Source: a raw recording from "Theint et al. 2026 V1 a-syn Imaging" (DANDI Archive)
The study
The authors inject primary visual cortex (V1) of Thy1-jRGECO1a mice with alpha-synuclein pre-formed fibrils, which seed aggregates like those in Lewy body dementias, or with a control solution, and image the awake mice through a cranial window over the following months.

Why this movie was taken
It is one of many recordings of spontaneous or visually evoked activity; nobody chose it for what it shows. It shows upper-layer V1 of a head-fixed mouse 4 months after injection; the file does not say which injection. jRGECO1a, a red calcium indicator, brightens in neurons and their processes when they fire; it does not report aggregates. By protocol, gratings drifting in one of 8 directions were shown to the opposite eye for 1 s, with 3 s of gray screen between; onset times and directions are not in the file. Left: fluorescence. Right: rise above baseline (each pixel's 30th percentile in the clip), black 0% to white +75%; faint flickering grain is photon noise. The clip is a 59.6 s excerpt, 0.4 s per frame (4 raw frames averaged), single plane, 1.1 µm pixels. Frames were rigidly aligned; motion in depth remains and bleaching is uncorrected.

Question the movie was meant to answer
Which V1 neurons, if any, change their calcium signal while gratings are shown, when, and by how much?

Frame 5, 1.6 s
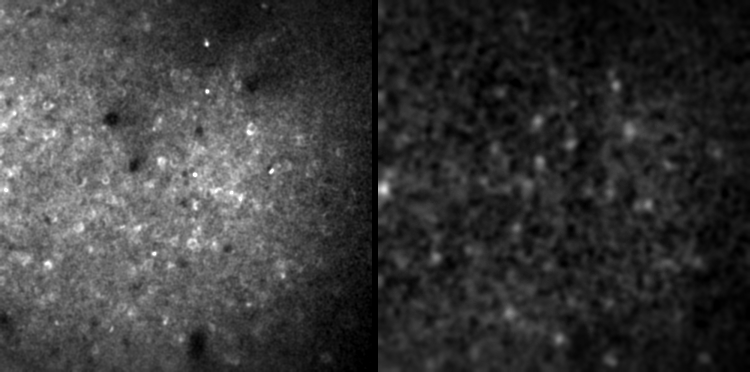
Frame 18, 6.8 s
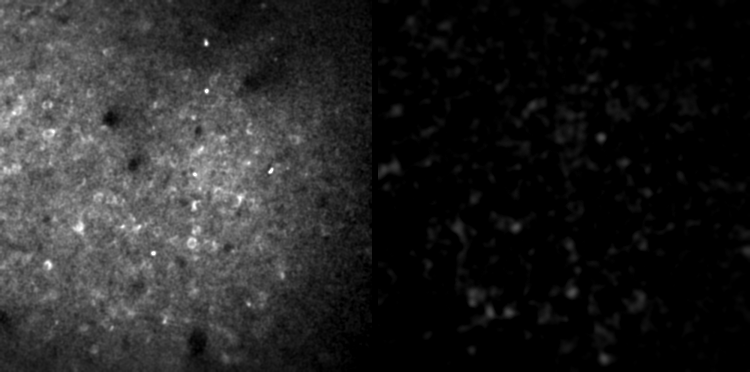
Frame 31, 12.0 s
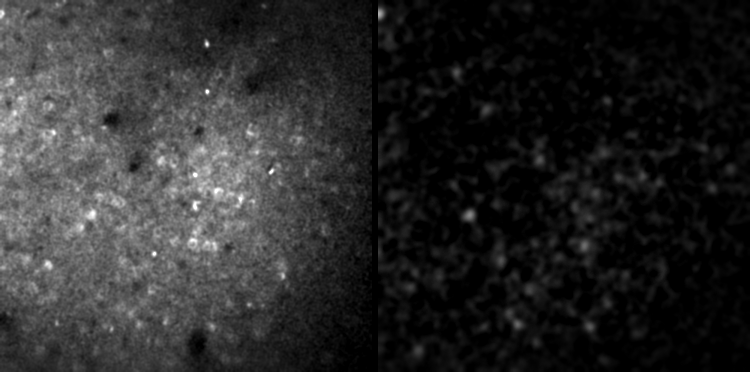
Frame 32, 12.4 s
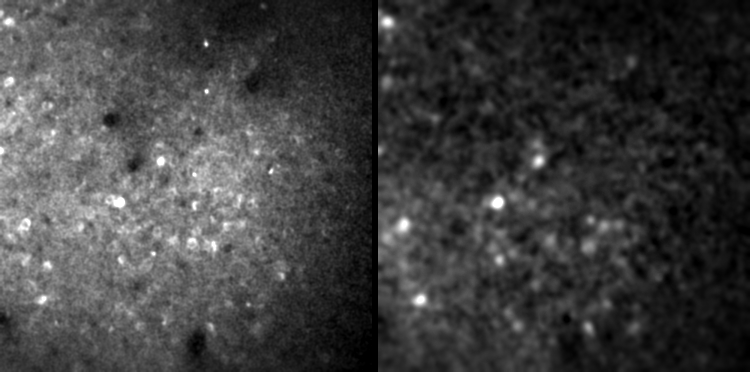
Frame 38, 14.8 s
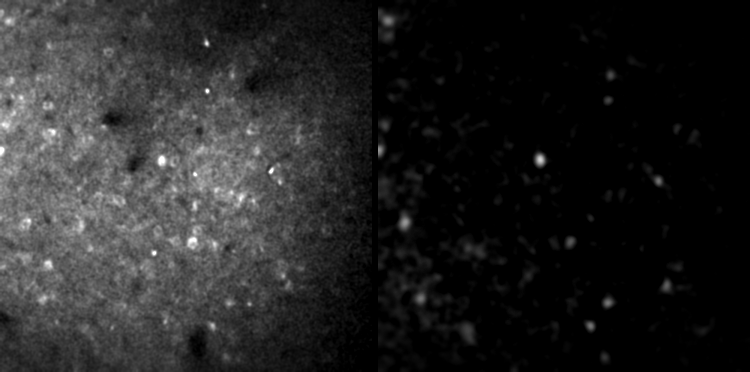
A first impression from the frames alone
One neuron fires in all fifteen 4 s cycles, always at the same point, whatever grating was shown. Frames and earlier measurements: the soma peaks at 1.6 s and every 4.0 s after that, by 34-70%, and each bout is gone within a frame or two. Its timing is steadier than the field-wide lulls, which wander between about 2.8 and 3.6 s of each 4 s block. Established: many excitatory neurons of mouse upper V1 prefer some directions and miss many trials. Inference: so reliable a cell may report the onset or offset of any grating (a luminance or contrast transient), or be very broadly tuned. A fixed stimulus-triggered movement is the main rival.

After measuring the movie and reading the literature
One visual-cortex cell answers all fifteen gratings
In the visual cortex of one awake mouse, one small cell-like spot beside a blood vessel brightened in 15 of 15 four-second cycles, always within the same 0.4 s bin, although other cells show at least four different activity patterns across those cycles; this fits a weakly tuned visual neuron that fires mainly when a grating appears, a known kind of cell, but the stimulus times are not in the file.

Three needed tests cannot be run: alignment to the stimulus log, the same cell in darkness (the black-screen movie of this mouse shows another field), and running, pupil or blink records. Cause and onset are therefore inferred.

What is seen is firm. Many upper-layer V1 cells miss trials; one compact spot beside the lower vessel missed none. It peaks in the same 0.4 s bin in 15 of 15 cycles, by 38-96% after neuropil subtraction against about 5% noise. The 4 s cycle explains 86% of its variance; no other tested period explains over 14% anywhere. Frame averaging cannot create this, since 40 raw frames fill exactly ten bins, but it hides finer jitter, and the excerpt is 600 of 1500 raw frames. Residual motion, the vessel and static spots do not follow it. It is 1 of 369 candidate spots, so the extreme of a distribution. Its response is about 6 µm wide without a ring: probably a soma cap, possibly a process.

"Whatever grating" was an assumption, now partly tested. The pattern of 106 other spots recurs eight trials apart (mean r 0.41, p 0.0005), also in 3 of 3 other grating movies and 0 of 2 black-screen movies. At least four patterns separate, and the target answers all four alike, 0.31-0.35. Eight distinct directions are not shown, as some slots look alike. Over eight slots its responses differ little (min/max 0.72, p 0.76) and it is the least selective of 19 locked spots. Power is 93% for strong tuning (min/max 0.3) but 44% for moderate (0.5), and only 5 of the 18 others are individually significant. So strong tuning is unlikely; moderate tuning is open. A spot at the lower edge gave conflicting flat and tuned results depending on its centre.

Onset or offset: 18 of 23 strongly locked spots start at the target's bin and mean activity falls three bins later, near the 1 s grating; five do not fit. The target puts 62% of its response into the first bin, the highest of 19, and Thy1-jRGECO1a decays fast. I infer an onset burst with a weak tail. Offset, or a movement triggered at each onset, remains possible.

Similar reliability appears in mouse 342 (2 of 285 spots) but not in the other two grating movies. The preprint could not be read. Nearest known: about a quarter of grating-responsive mouse V1 cells are not orientation selective (PMC7092962). What remains new is only the combination, in one cell, of full reliability, weak selectivity and onset dominance: a clean example of a known kind.

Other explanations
1. Offset or luminance-change response (about 15%): stimulus times unknown. Against: 18 of 23 locked spots would then be offset cells too, with 1 s of silence while the grating is on.
2. Stereotyped stimulus-triggered movement, blink or arousal (about 10%): no test possible without behaviour records. Against: no lateral shift with its pattern; no period-4 s locking in 2 of 2 black-screen movies, though those lack the trigger.
3. Ordinary moderately tuned cell with a strong response (not excluded; power 44% at min/max 0.5); differs from the main reading only in degree.
4. Depth motion, vessel edge or display artefact (<2%): neighbouring vessel and static spots do not follow it.
5. Neuropil (<2%): rises 3-15%, subtraction leaves 38-96%.
6. Selection among 369 spots: cannot give 15/15; the black-screen movie of mouse 698 reaches 6/15 at most. It does mean this is the extreme of a distribution.
7. Broadly tuned interneuron (identity, about 10%): PMC4460767 shows such tuning; Thy1-jRGECO1a is mainly pyramidal (PMC6181368).

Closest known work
Nearest: PMC7092962 (opened), mouse V1 with drifting gratings: about 24% of responsive neurons (1187/5020) were screened out as not orientation selective; superficial populations mostly weakly responsive and poorly selective. Same: unselective grating-driven cells are common. Differs: strong responders there tended to be more selective, this one is strong and weakly selective. Left as new: only the combination in one cell of 15/15 reliability, weak selectivity and onset dominance.
PMC6181368 (opened): Thy1-jRGECO1a, 8-direction gratings, fast decay, mostly pyramidal; anaesthetised, tuned examples.
PMC8114876 (opened): Allen data; trial CV as robustness, wide range between cells; no onset claim in the passages read.
PMC5955581 (opened): tuned and untuned layer 2/3 cells; untuned there includes cells with no modulation.
PMC4460767 (opened): VIP and PV cells broadly tuned; other cell class.
PMC4040453 (opened): V1 response variability, population statistics.
PMC12893793 (opened): orientation and mean luminance coding; only methods seen, not a test.

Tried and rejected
- Movement, vessel, focus as source: no modulation in its pattern (a check failed on a function argument).
- Other fold periods: nothing.
- Same cell in the black-screen movie: different field, so the reader's direct refutation test cannot be run.
- Streak near (328,155) as its dendrite: residual r 0.15, not established.
- 'All eight directions were seen' and 'tuned neighbours repeat', for all neighbours: narrowed after a check, which shows at least four patterns and 5 of 18 neighbours significant.
- Spot at the lower edge (360,233): equally flat over slots (min/max 0.70, sparseness 0.018) with residual r 0.46 to the target, so the target may not be the only flat cell; it was excluded from the 19 as ranked at its spot centre (358,226), where min/max is 0.30 and p 0.03. Conflicting, unresolved.
- Alpha-synuclein link: untestable, injection not stated.
- Raw processing: 40 raw frames make exactly 10 averaged frames per 4 s, so averaging cannot create the period, only hide jitter under 0.4 s and the exact latency. Rigid alignment moves whole frames and cannot brighten one spot. The dF/F panel was not used. The 60 s excerpt is 600 of 1500 raw frames, so '15/15' covers the excerpt only.

